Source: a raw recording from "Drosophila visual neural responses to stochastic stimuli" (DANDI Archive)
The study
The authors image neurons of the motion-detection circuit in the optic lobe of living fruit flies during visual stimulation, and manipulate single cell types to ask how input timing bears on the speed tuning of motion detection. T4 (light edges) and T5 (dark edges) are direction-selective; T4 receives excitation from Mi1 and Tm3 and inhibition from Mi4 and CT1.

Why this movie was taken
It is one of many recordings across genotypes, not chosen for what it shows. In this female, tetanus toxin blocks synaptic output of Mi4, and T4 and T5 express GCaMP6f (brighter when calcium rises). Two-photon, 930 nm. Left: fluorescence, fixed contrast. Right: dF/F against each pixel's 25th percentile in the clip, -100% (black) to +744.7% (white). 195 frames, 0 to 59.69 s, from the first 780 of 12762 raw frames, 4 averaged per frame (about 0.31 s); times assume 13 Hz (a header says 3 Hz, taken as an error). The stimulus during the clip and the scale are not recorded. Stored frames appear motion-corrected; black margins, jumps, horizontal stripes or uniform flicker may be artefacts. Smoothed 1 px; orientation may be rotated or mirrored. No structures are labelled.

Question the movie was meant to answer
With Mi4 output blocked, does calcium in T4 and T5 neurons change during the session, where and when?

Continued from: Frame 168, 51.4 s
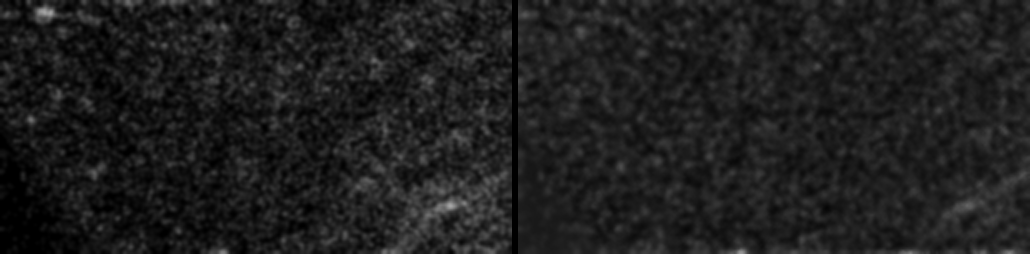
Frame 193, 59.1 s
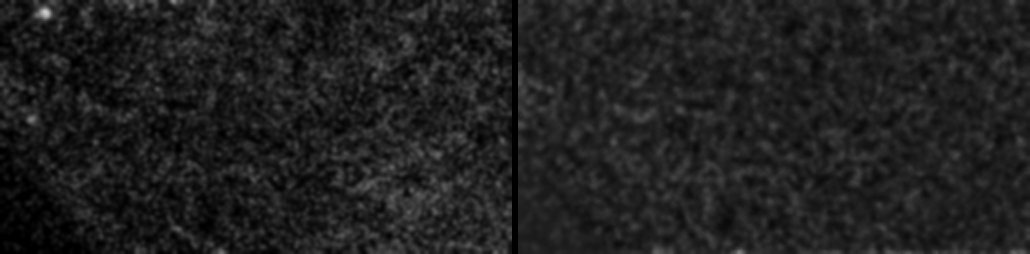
The corner bundle of T4/T5 neurites settles back to low calcium, leaving the whole field near rest. Its short bright segment is still distinct at 52.6 s, dims by 53.8 s and is lost in the background by 55.4 s, with no clear recurrence through 59.1 s. This decline takes a few seconds, slower than GCaMP6f decay after one brief rise, so calcium entry probably tapered off while pumps cleared the rest. Slow focal drift could look the same, and a small registration shift accompanies the loss at 55.4 s. The corner neuropil keeps a diffuse glow with little dF/F, which fits resting indicator fluorescence rather than activity.

Across the minute, T4/T5 signals came mainly as three waves that crossed the array in about two to three seconds each, two one way and one the other, with long quiet periods between them despite blocked Mi4 output. Other flies show waves at the same times, so a common stimulus almost certainly set the timing. Apart from the silence at 46-48.5 s, which other Mi4-blocked flies do not share, nothing sets this fly's pattern apart, and none of it can be attributed to Mi4 loss.

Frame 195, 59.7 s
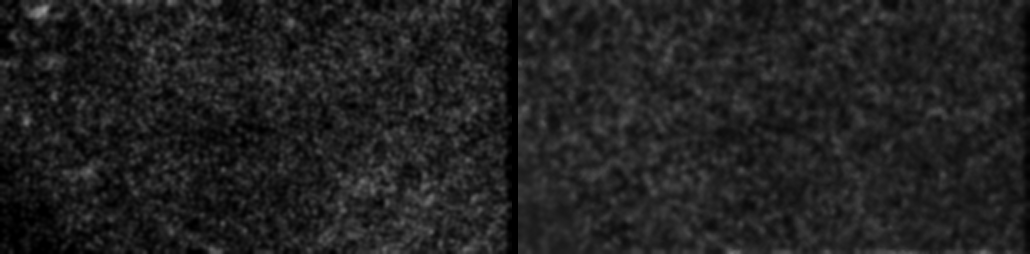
The T4/T5 neurites end the clip near resting calcium, with no response beyond frame-to-frame flicker. A small faint spot near the border at 59.4 s has no more dF/F than noise and is not sustained at 59.7 s. The corner bundle stays silent, and its neuropil keeps only a diffuse resting glow. The unlabelled margin begins to brighten slightly in the last second, as it did when the display seemed to brighten before the first wave. A second Mi4-blocked fly is already responding by 59.4 s, so the clip may stop just as another stimulus arrives.

At rest, few voltage-gated channels are probably open, and pumps hold calcium low, perhaps helped by remaining inhibition from CT1. A steady, moderate calcium elevation would be absorbed into each pixel's own baseline, so the quiet periods rule out large fluctuations but not a raised resting level caused by Mi4 loss. Testing that would need an absolute calcium measure in matched control flies, and testing motion tuning would need the stimulus record.

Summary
T4/T5 neurons turn local changes in light into direction-selective signals. From other work, T4 combines Mi1 and Tm3 excitation with Mi4 and CT1 inhibition on the side that suppresses wrong-way motion (PMC7069908). Here tetanus toxin blocks Mi4 output, and GCaMP6f reports T4/T5 calcium.

One cluster was already bright at 0.0 s and recovered by 1.5 s. After weak rises at 8.3-10.8 s, three waves crossed the array. At 11.1-14.2 s activity passed along a row of clumps, to two linked swellings and then oblique strands, while a second wave ran along the border band; one clump stayed raised until 16 s and was near rest by about 18 s. At 23.1-24.9 s a weaker wave went the same way to the same clump. At 33.2-35.7 s a wave ran the opposite way. Weak strands came and went in one corner at about 38-54 s, and the field ended quiet.

Each site probably depolarised as a moving edge reached its receptive field, opened calcium channels, then recovered as pumps cleared calcium. Other flies respond at the same times, including a second Mi4-blocked fly whose brain hardly moved, and the reference spots stay in place where visible. Brain movement therefore does not explain the waves.

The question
Yes. With Mi4 output blocked, T4/T5 calcium changes strongly, in three travelling waves separated by quiet. The forward and reverse waves use two neighbouring rows of sites, each much weaker or nearly silent during the other, so direction-specific responses persist without Mi4 output. Three limits remain. Blank margins hide the reference spots at 11.4-11.7, 23.4-23.7 and 35.1-35.7 s, so positions there are less certain. T4 cannot be separated from T5, and a steadily raised resting level would be hidden in dF/F. One clip per genotype and no stimulus record cannot show whether Mi4 loss changes response strength, speed tuning or recovery; a fly with no manipulation also shows the waves.

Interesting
1. The forward and reverse rows may be two neighbouring lobula plate layers with opposite preferred directions. Confidence is moderate, because the second Mi4-blocked fly shows the same arrangement. Opposite moving edges with a layer marker, in toxin and control flies, would measure how much direction selectivity remains.

2. The border band and the swellings join the waves at 11-14 and 33-36 s, when background light is rising, but barely join the one at 24 s, when it is falling. The band may hold T4 dendrites, which prefer bright edges, while the clump row mixes T4 and T5 terminals. Confidence is low to moderate. Expressing the indicator in T4 alone, with recorded bright and dark edges, would test it.

3. The same clump stays raised for several seconds after the first wave but recovers within about a second after the second. Prolonged excitation by a bright display could explain this, perhaps stronger in T4 without Mi4 inhibition, but flies with Mi4 intact also show late local activity. Confidence is low. Responses to a bright edge that stays on could be compared with and without toxin.

4. Other flies, two of them Mi4-blocked, respond again at 46-48.5 s, but this one shows almost nothing. Focal plane or individual variation is more likely than Mi4 loss. Imaging several depths would separate these.

